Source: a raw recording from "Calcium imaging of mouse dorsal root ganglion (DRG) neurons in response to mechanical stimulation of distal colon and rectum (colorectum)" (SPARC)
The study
The authors keep mouse colorectum, spinal nerves and T12 to S1 DRGs connected ex vivo in warm Krebs solution (32–34°C). They stimulate the colorectum mechanically (distension, mucosal shear), then chemically, to characterise colorectal sensory neurons and map which ganglia hold them.

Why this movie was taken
It records the L5 DRG of mouse 20200901 (saline group; other mice are in a zymosan group) during graded colorectal distension, 15 to 60 mmHg in steps, a stimulus read from the file name. "Lyr3" probably means a third focal layer; Lyr1 and Lyr2 files of this ganglion exist. VGLUT2 sensory neurons express GCaMP6f (brighter when calcium rises); only a small share of a ganglion's neurons serve the colon. Widefield. Left: fluorescence, reduced in size. Right: same field, aligned, each spot's rise over baseline relative to its surroundings (black none, white 5%), lightly smoothed; whole-field changes are hidden, and focus shifts, movement, debris or dust can light it up. 175 frames, one in 7 of 1225, so brief events can be missed. No time stamps, stimulus onset times or scale; complete recordings of this series last about 30 to 35 s.

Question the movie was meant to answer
Do any neurons in this ganglion change calcium during colorectal distension, and if so, which ones, when and for how long?

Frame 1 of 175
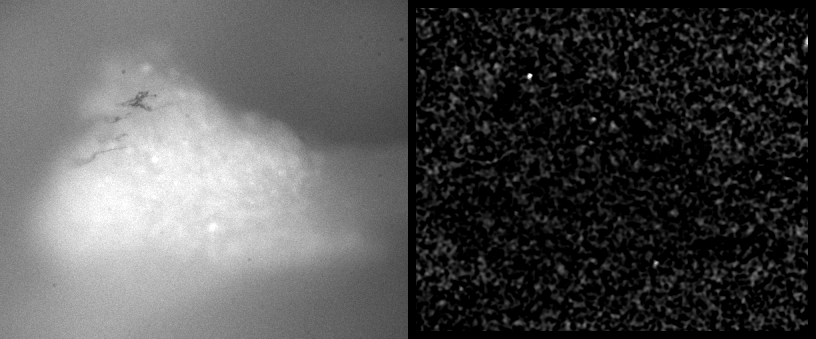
The L5 ganglion is at rest in this first frame, with no neuron clearly raising its calcium. It houses the cell bodies of pseudounipolar sensory neurons, each sending one axon branch to the periphery and one to the spinal cord. When the colorectum is distended, stretch opens mechanosensitive channels in afferent endings in its wall. Spikes then travel up the axon, and those that invade the soma open voltage-gated calcium channels, brightening GCaMP6f. In a similar preparation single spikes were resolved up to about 4 Hz, and faster firing merged into a raised level (PMC6513768). Graded pressure should separate low- from high-threshold afferents, but L5 may hold few or none: there, only 7 of 791 colorectal afferents lay in L5, all high-threshold, against 91% in L6.

Here the VGLUT2 neurons glow as a packed, hazy mass with a few brighter somata. That is resting fluorescence, which varies with expression, depth and resting calcium, and so is not evidence of firing. The rise map shows only noise-like speckle across ganglion and bath alike. Its few brighter points and a thin curved line lie near dark specks and a dark strand on the ganglion surface, possibly pigment or a vessel, so slight movement explains them better than activity. This frame alone cannot tell whether distension has begun.

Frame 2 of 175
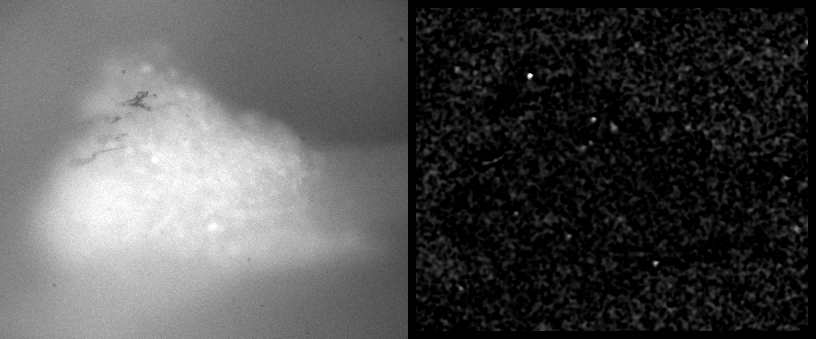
The ganglion is still essentially quiet, and no neuron shows a calcium rise I would attribute to colorectal stretch. The VGLUT2 somata keep their resting GCaMP6f pattern. The strongest points on the rise map persist beside small dark specks, and fainter ones appear over the bath, where there are no neurons to fire. A slight tissue shift, with alignment moving the specks relative to it, explains these best. Because similar specks also lie over the bath, they are more likely dust than the pigment I suggested earlier.

A few new faint points do fall over the cell-rich upper part of the ganglion, away from the dark strand. They could be the start of calcium entry in single somata, but they are weak and appear with the motion signals. A spiking afferent should brighten over a soma-sized patch, then decay as calcium is cleared; these need to grow or persist before they count as responses.

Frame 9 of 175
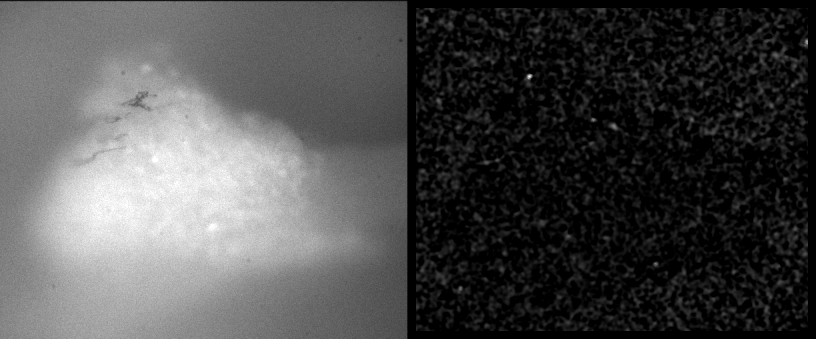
The colorectum is probably being distended for the first time as this interval ends, because the whole ganglion begins to shift at frames 8–9. The same shift comes at the same moment in two companion recordings of this ganglion and, at nearly the same moment, in an L6 ganglion from another mouse, where neurons fire with it. A pull carried along the still-connected nerves from the filling gut would move tissue on such a fixed schedule.

No L5 neuron has answered yet, though the step is under half a second old if the usual recording length applies. Most of the weak points over the cell-rich upper part come and go with the flicker or lie beside small dark specks.

One spot near the upper margin differs. It is about soma-sized, roughly 2% above its baseline, and steady from the start with no speck beside it, so a VGLUT2 neuron with mildly raised calcium is the better reading. Since it precedes the shift, this cell was probably firing on its own rather than responding to stretch.

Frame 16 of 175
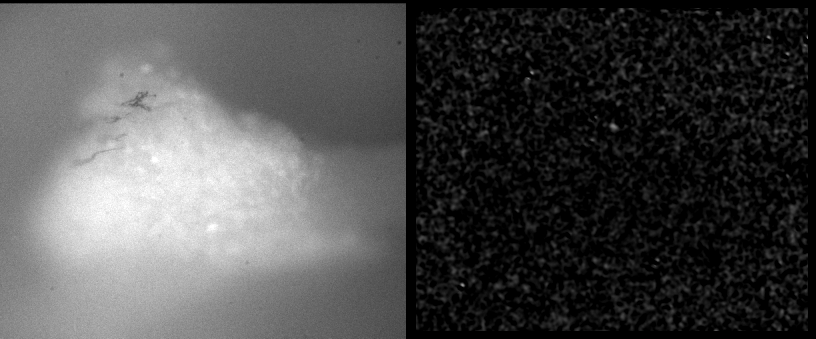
One VGLUT2 neuron near the upper margin keeps a weak calcium rise through the first pressure step, while no other neuron joins it. The ganglion completes its shift by about frame 11 and stays displaced. The curved mark along the dark strand and the marks beside specks collapse or split with that movement, but the soma-sized spot stays compact and at about the same strength. A displaced cell edge should have changed with them, so low-rate ongoing firing explains the spot better.

Because the signal was there before the gut was stretched and does not grow during it, this is not a distension response. If the shift does mark the lowest step, probably 15 mmHg, low-threshold colonic afferents should have fired within about a second; none is visible here. That fits a ganglion in which few cells serve the colon.

The new points over the bath lie beside dust and reflect tissue movement, not neurons.

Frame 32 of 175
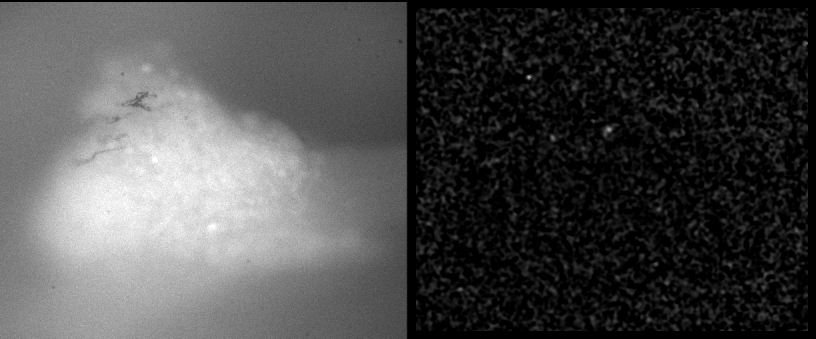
Two neighbouring VGLUT2 neurons near the upper margin exchange activity, and a third soma starts to load. The cell that has been weakly raised since the start fades over frames 17–30, while another, about one soma's width further into the ganglion, rises to roughly 2–3% above baseline. Around frames 20–23 both are visible side by side, so this is a handover between two cells and not one cell flickering. Pumps are presumably clearing calcium from the first as spikes begin to load the second.

From about frame 25 a separate patch climbs slowly in the upper ganglion, away from specks, and by this frame it is above the flicker. Gradual growth over more than a second suggests low-rate firing adding calcium spike by spike.

The tissue stays displaced by the first pressure step until about frame 31, then slips back. None of these changes begins with the step or ends with its release, so spontaneous firing is the better explanation.

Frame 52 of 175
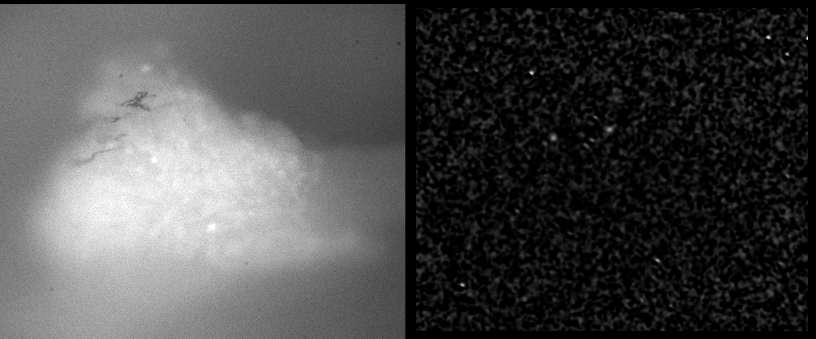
Two VGLUT2 neurons hold raised calcium together, each about 2–3% above baseline, while most of the ganglion stays quiet. The patch in the upper ganglion reaches its maximum around frames 35–43 and then sags slightly; its neighbour just inside the upper margin stays up throughout. Over about 4 s, if the usual recording length applies, GCaMP6f would have decayed without fresh entry, so repeated spikes are probably reloading both somata. A third, fainter soma higher in the ganglion rises briefly around frames 35–43.

Movement does not explain them. The tissue returns to rest at about frame 33–38 and shifts again at about frame 40, when the colorectum is probably taken to its second pressure step. Marks beside specks, including thin arcs near the margin cell, change with these shifts, whereas both patches carry straight through.

That also argues against stretch as the cause. Both neurons were already active between steps, and neither steps up when the tissue is pulled again. Their firing is more likely spontaneous, or driven by something other than the gut.

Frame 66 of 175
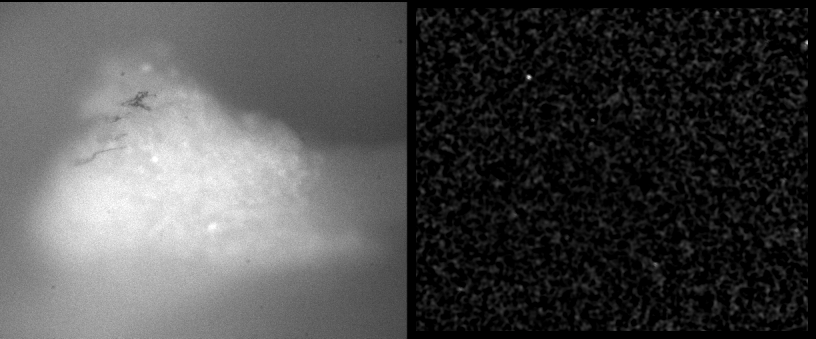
Both active VGLUT2 neurons lose their calcium signal, returning the ganglion to quiet. The patch in the upper ganglion sinks gradually from the start of the interval until it reaches the flicker by about frame 62–66. Its neighbour nearer the upper margin holds until about frame 58, then falls over roughly 1.5 s, if the usual recording length applies. Firing probably slowed or stopped at different times in the two cells, letting pumps and mitochondrial uptake clear the somata.

The strong marks beside dust over the bath behave differently. They stay up until about frame 63 and then drop abruptly as the tissue slips back, which probably marks the end of the second pressure step. Both somata were already fading before that, so neither the relaxation of the tissue nor the fall in pressure started their decline. The end of the margin cell's fall overlaps the release, but its rise predates this step, so it is still not a stretch response.

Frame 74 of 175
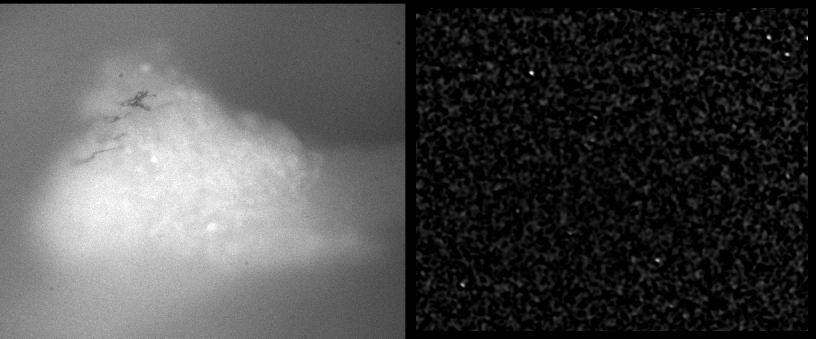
The ganglion's neurons stay quiet as the gut is probably stretched a third time: neither earlier active VGLUT2 neuron regains a soma-sized calcium rise, and no new cell joins them. At about frames 72–74 the whole ganglion shifts, further than before. Sharp points then light up almost together beside the dust over the upper bath and the lower field, and the persistent mark beside the dark speck on the upper ganglion dips and returns slightly displaced. Points this small, appearing together where there are no somata, are motion signals rather than GCaMP6f reporting spikes.

Because colorectum, nerves and ganglia are still connected, inflating the gut tugs on the ganglion. The shift comes on the same schedule in companion recordings of this ganglion and in an L6 ganglion of another mouse, where neurons fire with it, so it serves here as a marker of the pressure step. The silence of L5 so soon after it argues against a fast-responding colonic afferent in this focal plane, although the step has only just begun.

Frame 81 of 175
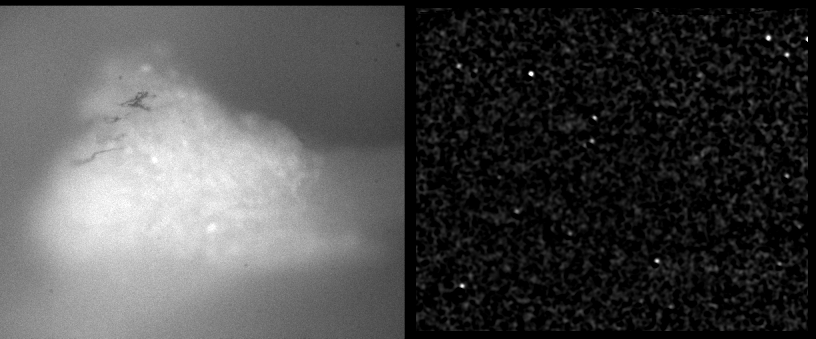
A faint, broad rise begins at the ganglion margin away from the dark strand, where rounded VGLUT2 somata stand out, while neurons elsewhere stay quiet. This soft, partly arc-shaped patch shows late in the interval and holds roughly the same place, only just above the flicker. Its size would suit calcium loading in one soma as spikes invade it, but an arc at a cell edge also fits slight movement. It needs to fill in and persist before it counts as a response.

The weak flecks over the cell-rich part have meanwhile sharpened into two fixed points. They are far smaller than somata and strengthen alongside marks over the bath, so small debris against displaced tissue explains them better than firing. The ganglion stays shifted throughout, drifting slightly further, as expected if the third pressure step is being held. A margin cell that begins only about a second or more after the pull would be a late responder to that step, or unrelated to it; a single faint patch cannot decide.

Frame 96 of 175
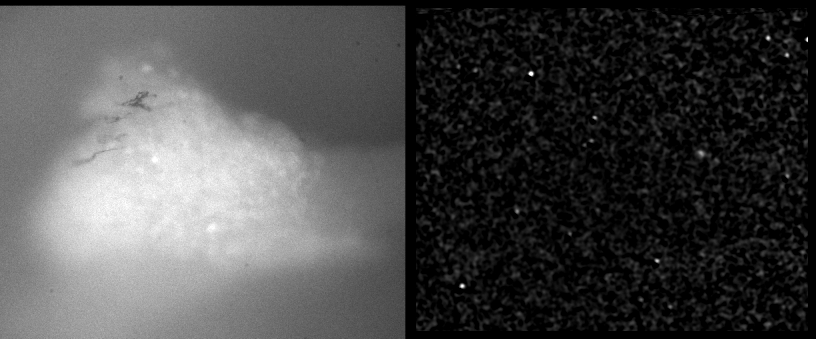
One VGLUT2 neuron at the ganglion margin away from the dark strand is probably loading with calcium. The faint, arc-like rise there sinks nearly into the flicker, then at about frames 86–90 becomes a compact core with a soft halo, some 3% above its earlier level. It stays in the same place up to this frame, among rounded somata. A rise over about a second to a plateau fits spikes invading the soma faster than pumps can clear the calcium, probably from repeated firing and not one brief burst.

Movement is a poor explanation. The tissue has already been sitting nearly still in its displaced position for more than two seconds, if the usual recording length applies, and marks beside dust hold or fade while this patch strengthens. A dim neighbouring point may be the cell's rim or another cell.

The third pressure step is probably still on, but the cell loads some 2–3 s after it began. A directly stretched afferent usually answers sooner, so a delayed response is possible and spontaneous firing at least as likely.

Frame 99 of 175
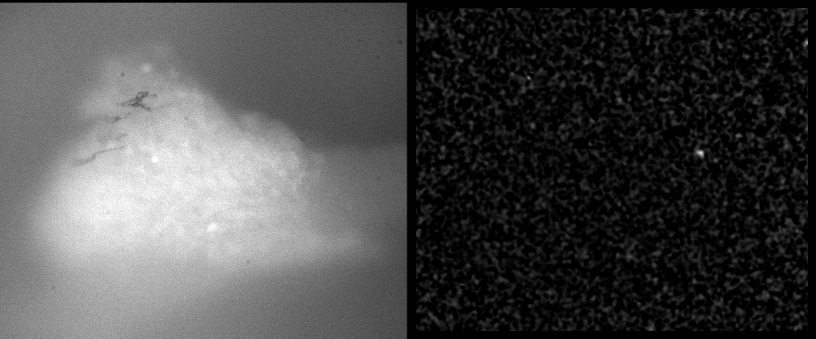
The neuron at the ganglion margin keeps its calcium raised while the stretch is probably being released, so a real calcium signal is now the better reading. Over roughly half a second, if the usual recording length applies, the tissue slips back and the marks beside dust over the bath and on the ganglion nearly all vanish, as does the faint arc near the tapering end. A displaced cell edge should have faded with them, but this soma-like patch stays in place with a brighter core.

The same moment tests the cause. If the firing were driven by the third pressure step, it should begin to fall as the gut relaxes; instead the signal strengthens slightly. The interval is short, and GCaMP6f lags, so a slow after-discharge is not excluded, but ongoing activity independent of pressure fits more simply.

The rise is only a few percent, though widefield haze from neighbouring somata would dilute it. The dim point beside it also persists, perhaps part of the same cell or a weakly active neighbour. All other neurons stay quiet.

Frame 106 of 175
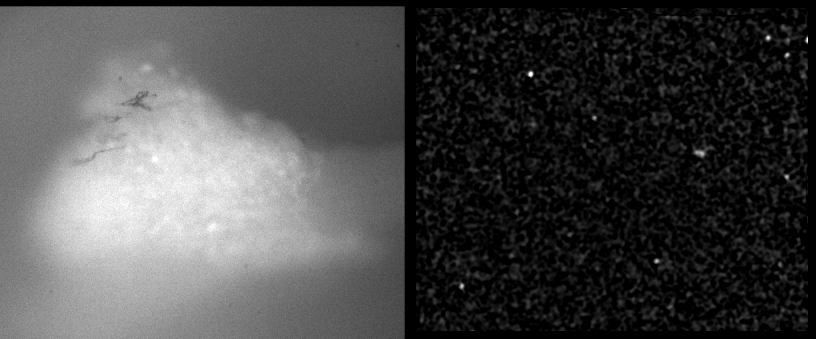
The neuron at the ganglion margin still holds raised calcium, now for about 3.5 s if the usual recording length applies, so spikes are probably still reloading the soma. Early in the interval its compact core loses its peak and spreads sideways into a short, two-lobed bar, which then stays in place to this frame. The second lobe could be another part of this cell or an overlapping neighbour becoming active.

Its activity spans the whole pause after the third pull on the tissue. A neuron driven by colorectal stretch should have been falling silent while the gut was relaxed, so persistence through the pause weighs against distension as its drive.

In the last two frames the ganglion shifts abruptly, further than at any earlier pull, and dust marks flash across bath and ganglion. This probably marks the fourth and highest pressure step, likely 60 mmHg. The margin patch barely changes: it is neither an edge artefact of movement nor boosted at once by the stronger stretch. No other neuron has clearly joined in yet.

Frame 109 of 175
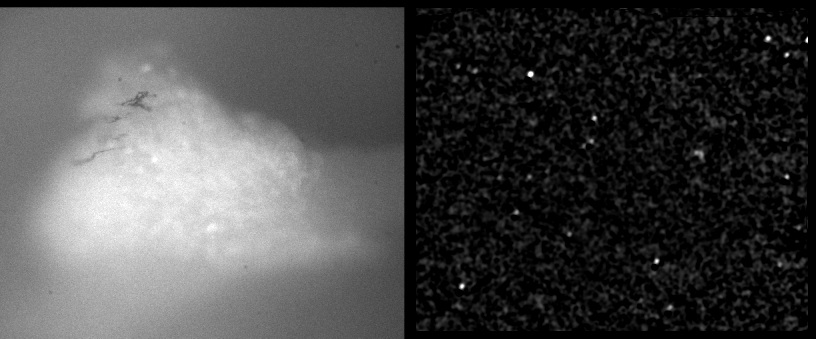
The neuron at the ganglion margin stays calcium-loaded as the highest pressure step begins, and its level is essentially unchanged. Its patch bends from a short bar into a small hook, but its strength does not fall, so the new outline is no evidence for slowing firing or clearance. A hook could be one soma's curved rim, or two touching cells with unequal calcium. Its indifference to the strongest pull on the tissue again suggests firing that does not depend on stretch.

The shift also lights many small points beside dust over the bath and on the ganglion, and two on the upper ganglion strengthen with them, so these are motion signals. One faint point in the central ganglion, beneath the dark strand, appears among them. It could be another speck or a soma starting to load; so far it cannot be told apart.

No neuron gives the abrupt, strong rise that a high-threshold colonic afferent might give to this step, though less than a second of it has passed.

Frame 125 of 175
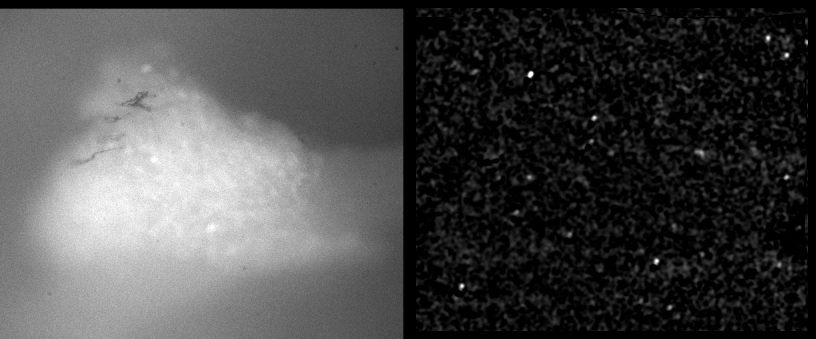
A second VGLUT2 neuron loads and begins to clear while the margin neuron holds its calcium on a plateau. The point in the central ganglion, beneath the dark strand, climbs to about 2% above baseline near frame 118 and then sags. The tissue and the dust marks stay displaced and nearly constant over that time, so the rise and fall belong to the cell. A third soma, deeper toward the tapering end, starts a slow weak rise at about frame 118.

The central neuron deserves attention because it starts near the onset of the highest pressure step, as a high-threshold afferent would. Yet it climbs over some 2–2.5 s, if the usual recording length applies, and sags while the stretch is still held. The same place stays silent at this step in a companion recording focused at nearly the same depth. It is a candidate at best.

The margin neuron's patch keeps its place and strength; its outline flips between hook, wedge and two-lobed bar no more than the flicker. Raised for over 7 s, it must be receiving fresh calcium, probably from sustained firing.

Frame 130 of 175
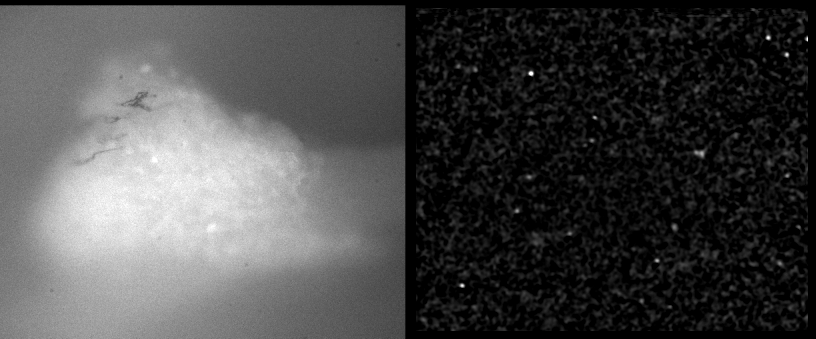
At least three VGLUT2 neurons now carry raised calcium, though none keeps step with the stretch. The margin neuron stays loaded, with its two-lobed patch unchanged. The cell deeper toward the tapering end, which has been climbing for more than a second, is near its maximum of about 2%, a soft, rounded point with no obvious speck beside it. The central neuron beneath the dark strand continues to fade.

The marks beside dust hold almost until the end, then start to drop at about frame 129–130 as the tissue slips back, probably the release of the highest pressure step. The margin and tapering-end patches do not drop with them, so neither is a static edge shift.

The tapering-end cell began roughly 2.5 s into the step and the central cell was already clearing before its end. Staggered, slow starts like these look more like independent low-rate firing in separate somata than a shared response to colorectal pressure.

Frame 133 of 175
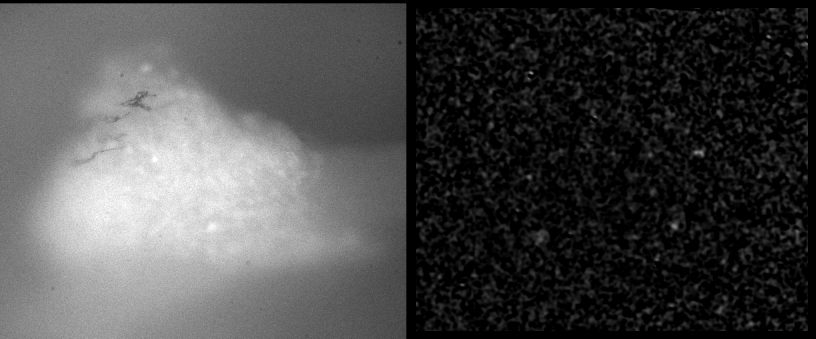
As the gut probably relaxes from its highest pressure, several VGLUT2 neurons remain calcium-loaded and a new one begins. Over about half a second, if the usual recording length applies, the sharp marks beside dust and surface specks collapse almost to the flicker. The margin neuron keeps its two-lobed patch, and the cell toward the tapering end holds its bright core, so sustained firing explains both better than displaced edges. The central neuron beneath the dark strand survives as a fading point.

A softer patch in the hazy, out-of-focus lower ganglion gathers into a rounded, soma-sized disc, about 1% above baseline. A deeper neuron beginning to load would look this diffuse. Its start coincides with the tissue settling, so a focus change could contribute, and it needs to persist.

The neurons' timing does not suit stretch as a shared drive: activity is holding or starting while the pull on the tissue disappears. A discharge triggered by the release is possible for the lower cell, but a single coincidence is weak evidence.

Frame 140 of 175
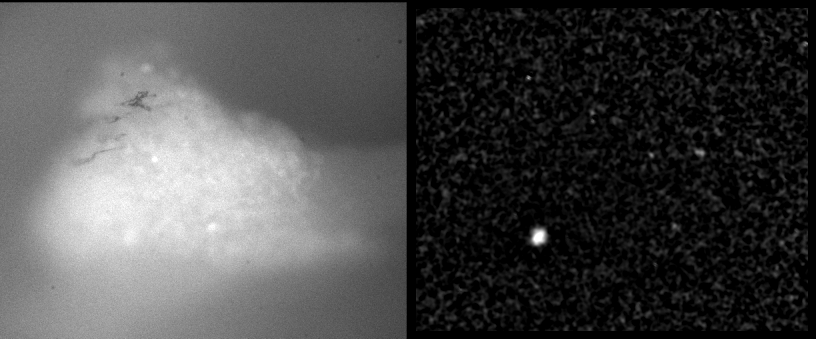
One VGLUT2 neuron in the hazy lower ganglion now fires strongly, giving the movie's first unmistakable calcium response. Its faint disc brightens slightly, then within about 0.4 s, if the usual recording length applies, jumps to a compact, soma-sized signal at the map's 5% ceiling; its raw fluorescence is about 6% above baseline. Marks beside dust and specks stay weak, so a focus change cannot explain it.

Such a step probably means a sparse discharge turned into a burst of spikes, opening somatic voltage-gated calcium channels faster than pumps could clear the load. The signal then stays near its peak for about 0.6–0.8 s, so firing probably continued briefly.

The timing argues against direct stretch. The ganglion had already slipped back from the fourth and largest pull about a second before this jump, and it stays still. An after-discharge is possible, but a spontaneous burst is simpler.

The margin neuron and the cell toward the tapering end keep weak signals. A small soma just inside the margin neuron begins to brighten, while the central cell fades.

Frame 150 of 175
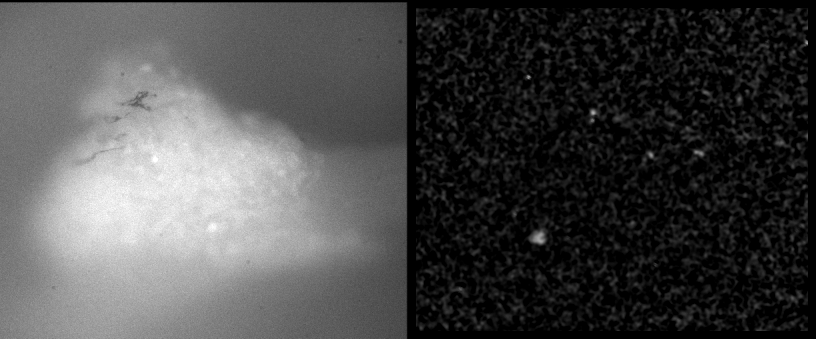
The strongly active neuron in the lower ganglion is winding down its discharge and clearing calcium. Its signal stays near its peak until about frame 142, then declines steadily, reaching half by about frame 149–150, to a grainy, moderate patch in the same place. The soma also sinks back into the raw haze. A rise in under half a second followed by a fall over some 1.5 s, if the usual recording length applies, is a classic somatic transient: spikes load calcium quickly, then pumps, mitochondria and indicator unbinding set the decay. In a similar preparation GCaMP6f resolves single spikes at 4 Hz (PMC6513768), so this slow fall may also include firing that tapers off.

A smaller soma just inside the margin neuron rises to about 3%, peaks near frame 144 and fades to roughly half by this frame. It is a second neuron's transient: the tissue is still, and no speck lies beside it.

The margin neuron persists, while the tapering-end cell dims toward the flicker. None of this coincides with a pull on the ganglion, so no cell here can be called a stretch responder.

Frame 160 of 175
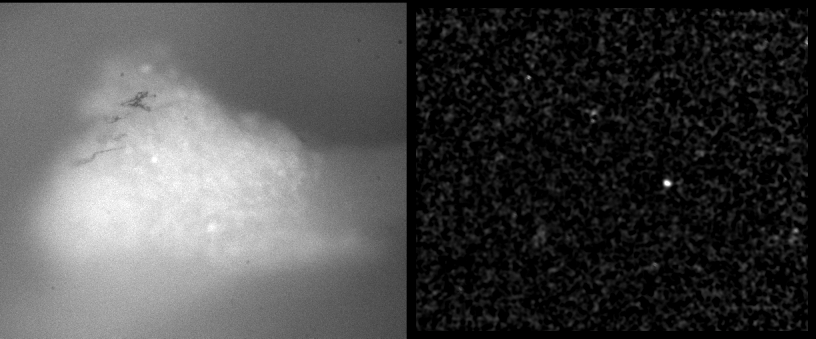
A second VGLUT2 neuron, deeper among the somata than the margin neuron, now fires strongly. It rises from the flicker within about 0.4 s at frames 155–156, if the usual recording length applies, dips slightly, then climbs to about the map's ceiling. A first burst followed by more spikes, adding calcium before the first load clears, would produce this. The spot is smaller than the lower neuron's, fitting a sharper, shallower soma, and it lies beside no obvious speck. Marks beside dust stay weak, so movement is an unlikely cause.

The lower neuron meanwhile nearly finishes clearing, so its burst has ended. The margin neuron weakens, suggesting its long firing is slowing; the small soma just inside it fades to the flicker.

Neurons thus take turns rather than rising together. Different stretch thresholds cannot explain the order, because the ganglion shows no further pull: this cell starts about 5 s after the last one relaxed. Independent spontaneous firing, perhaps from somata or from axons cut in the dissection, is the better guess.

